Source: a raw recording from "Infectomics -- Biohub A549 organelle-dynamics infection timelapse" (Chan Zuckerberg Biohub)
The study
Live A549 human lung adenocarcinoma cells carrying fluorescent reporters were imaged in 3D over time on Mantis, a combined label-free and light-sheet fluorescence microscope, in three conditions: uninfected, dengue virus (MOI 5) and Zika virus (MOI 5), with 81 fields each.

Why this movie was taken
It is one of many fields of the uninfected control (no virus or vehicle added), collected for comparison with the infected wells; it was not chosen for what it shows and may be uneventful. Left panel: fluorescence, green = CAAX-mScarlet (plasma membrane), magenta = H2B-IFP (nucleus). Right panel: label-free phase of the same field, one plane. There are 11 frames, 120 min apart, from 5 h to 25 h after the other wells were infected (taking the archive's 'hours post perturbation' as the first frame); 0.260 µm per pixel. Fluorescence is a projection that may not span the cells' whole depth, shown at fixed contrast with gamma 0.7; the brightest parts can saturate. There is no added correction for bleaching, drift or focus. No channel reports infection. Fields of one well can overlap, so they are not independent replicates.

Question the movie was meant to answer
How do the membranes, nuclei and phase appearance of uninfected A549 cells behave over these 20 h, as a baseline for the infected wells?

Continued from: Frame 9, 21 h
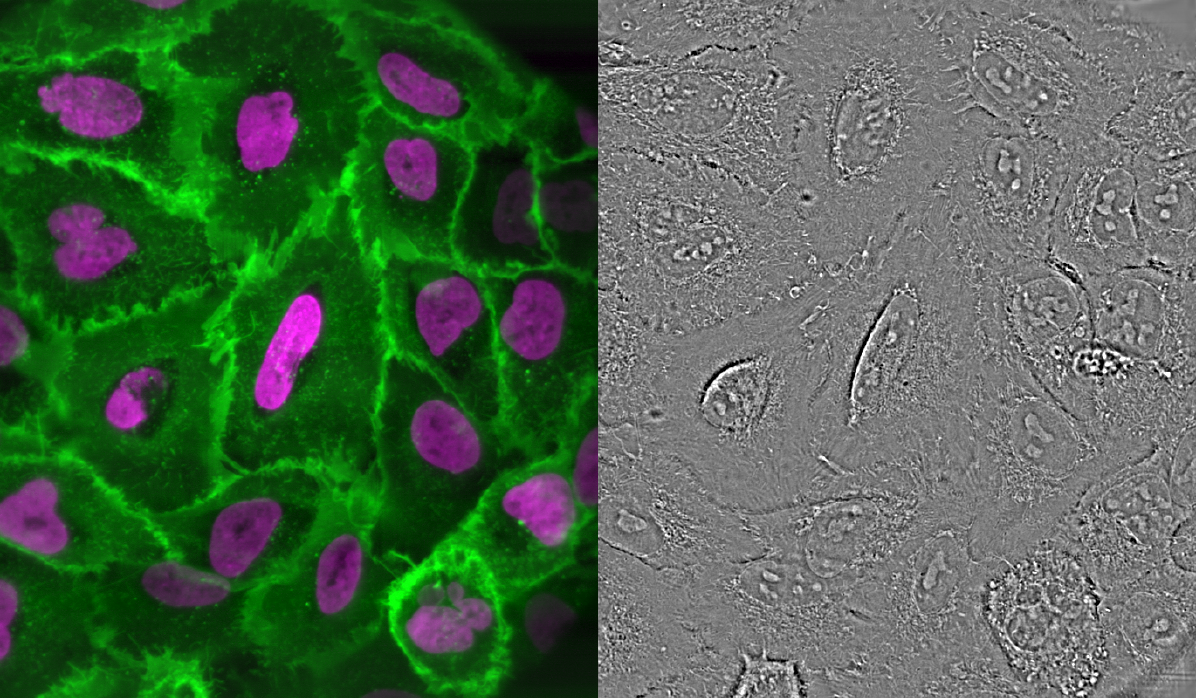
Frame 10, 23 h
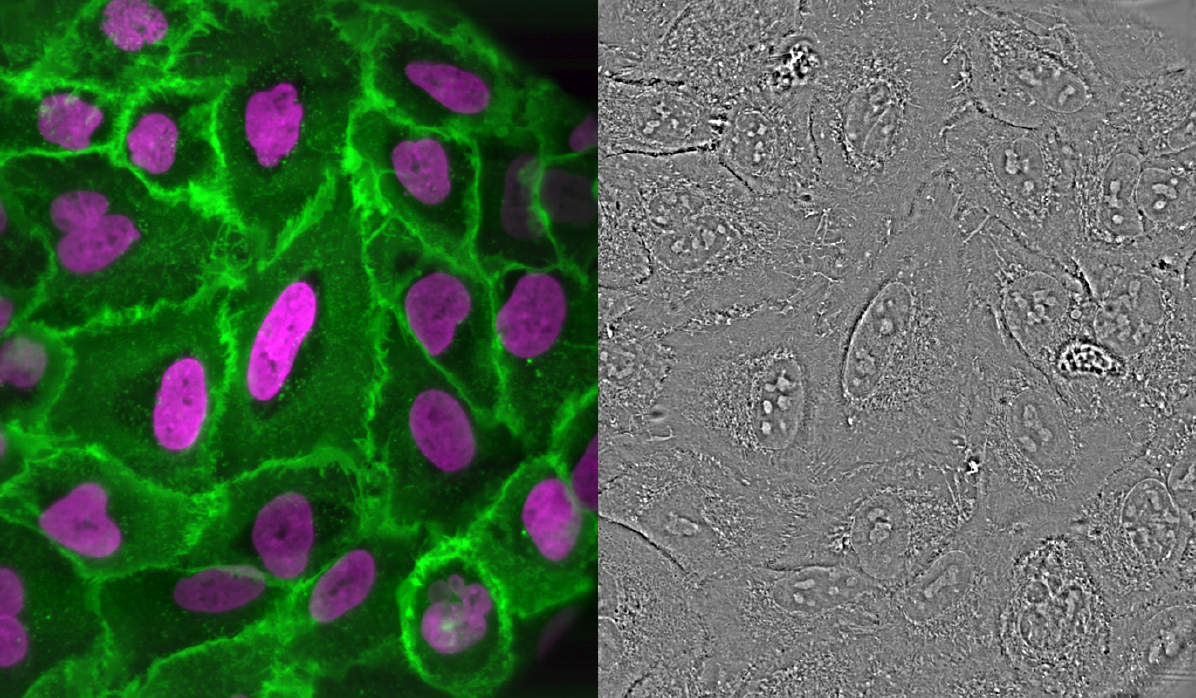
The nucleus left of centre has largely recovered: H2B now fills a smooth oval about 24 µm long, between its 22 µm at 5 to 9 h and its 26 µm at 15 h, and phase shows clear nucleoli with no sharply refractile edge. It contracted, buckled and re-expanded over about 6 h in a cell that stayed flat. Lasting damage is therefore unlikely; probably tension or compression on the nucleus changed and then returned. It also moved roughly 13 µm toward its elongated neighbour, so migration may have contributed.

Proliferation continues at upper left, where two smaller nuclei with nucleoli and a CAAX-positive border replace the single large, budded nucleus. They are probably its daughters, so its irregularity, which I thought might reflect a lasting defect, apparently did not prevent division. Above them, at the top edge, another nucleus is probably in prophase: its H2B is broken into coarse, bright grains and phase shows no clear nucleoli.

The micronucleated cell stays rounded, with several distinct H2B bodies but no disintegration. The vesicle cluster looks broader again, which weakens my breakdown reading. The angular cell at the bottom edge is no longer visible, so its fate is unresolved.

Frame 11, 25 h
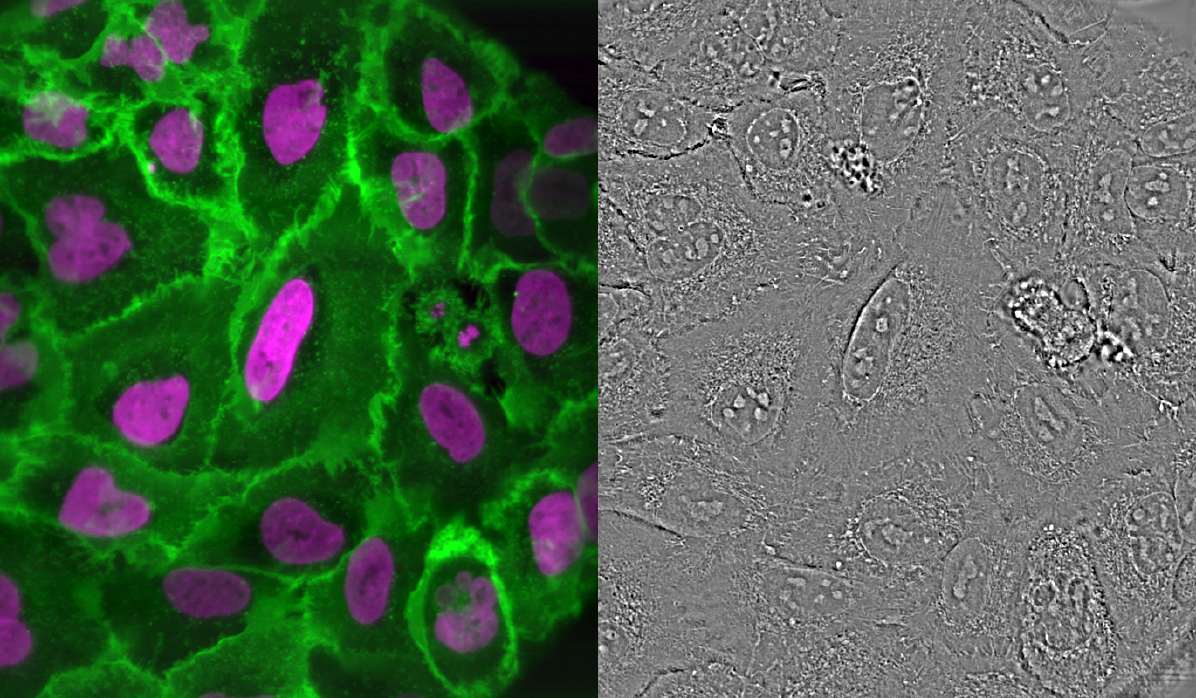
The spread cell right of centre, with a notched but intact nucleus at 23 h, is probably dividing. It has drawn up into a coarse, refractile body about 27 µm long, indented between two lobes and blebbing at both ends, and its H2B forms one small cluster in each lobe, about 10 µm apart along the long axis. The beaded clusters look like the ends of two chromosome sets in late anaphase or telophase, mostly above the projected depth. Anaphase cells lose cortical actomyosin at their poles [PMC8490981], which would favour blebs there. CAAX marks only the ragged underside, with fibres and dark gaps where the cell has pulled away from its neighbours. Apoptosis remains possible because the clusters are small and unequal, and no later frame shows daughters. The vesicle cluster still lies beside this cell.

At the top edge, the grainy nucleus of 23 h has been replaced by lobed nuclei on either side of a CAAX-positive border, probably its new daughters. The two-lobed nucleus at left still sits in one cell.

The micronucleated cell still has not fragmented, so persistent nuclear abnormality need not bring rapid death. The nucleus left of centre has shortened and broadened at unchanged area while keeping nucleoli, so its shape probably fluctuates. The uninfected baseline therefore includes division, motility, and two-lobed and micronucleated nuclei, none of them specific to infection; death is not clearly shown.

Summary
A549 cells form a motile, proliferating sheet: protrusions cover bare areas, cell edges rearrange, and cells retract, divide and respread. Near-confluent at 5 h, the sheet closed and opened gaps until about 11 h and then stayed largely continuous. One cell was probably in mitosis at 7 h, and daughter pairs probably appeared at 9, 17, 23 and 25 h. The best-supported division was in the upper-right cell, with two condensed chromatin masses at 13 h, then two nuclei with nucleoli and a CAAX-positive border at 15 h. Those nuclei had straightened by 17 h, consistent with recovery after mitotic exit. A cell right of centre at 25 h, with one H2B cluster in each lobe of a waisted, blebbing body, is probably in late anaphase or telophase; death is the alternative.

Two mitoses probably went wrong. An upper-left cell, apparently in prometaphase at 5 h, showed two joined nuclear outlines in one cell from 7 to 25 h. The vesicle-rich cell at lower right rounded at 11 h, showed a lobed nucleus with pale H2B bodies from 13 h, and remained unfragmented at 25 h. The nucleus left of centre compacted between 15 and 17 h, stayed compact to 21 h, then enlarged by 23 h, so its shape fluctuates. Most other cells remained spread, with nucleoli.

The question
The movie answers partly. Uninfected membranes stay continuous but mobile, with ruffles and retraction fibres (11 and 15 h). Nuclei are mostly smooth and oval, but lobed, notched and micronucleated forms occur (5, 15, 21 and 25 h). Phase shows persistent nucleoli, alongside refractile granules and vesicles (5, 21 and 25 h). Division is clearest at 13–15 h; no death is clearly shown. Rounding, blebbing, irregular nuclei or vesicles alone therefore cannot identify infection or death. One field cannot give reliable rates, two-hour gaps hide most mitoses and make lineages uncertain, and limited depth can mimic chromatin loss, especially in rounded cells. Effects of dengue or Zika require the infected wells.

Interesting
1. The nucleus left of centre reversibly compacted and seemed to fold (17–23 h) while its cell stayed flat; its H2B outline shortened from about 26 to 16 µm and returned to 24 µm. Changing actin tension could explain this: in endothelial cells, nuclei that round up wrinkle at constant volume [PMC12910434]. I am fairly sure of the shape change, unsure of the cause. Full-depth imaging every few minutes with actin and lamin reporters, plus myosin inhibition, would test it.

2. Two cells seem to have tolerated mitotic errors. In other cells, failed cytokinesis leaves two nuclei, whereas slippage before segregation leaves one, often deformed [PMC13672370], and most micronuclei persist unaltered [PMC7502055]. The upper-left cell fits the first better and the lower-right cell the second. Persistence is clear for about 18 and 12 h; the mechanisms are guesses. Lamin and centromere staining, p53/p21 measurement and longer tracking would test origin and fate.

3. An H2B-free CAAX ring lasted from about 9 to 15 h, became a spindle at 17 h, and may have become the vesicle cluster seen from 19 to 25 h. It could be a cell fragment later engulfed by a neighbour. Confidence is low because continuity was lost. Faster 3D imaging with lysosome and phosphatidylserine markers could distinguish uptake from a vacuole.

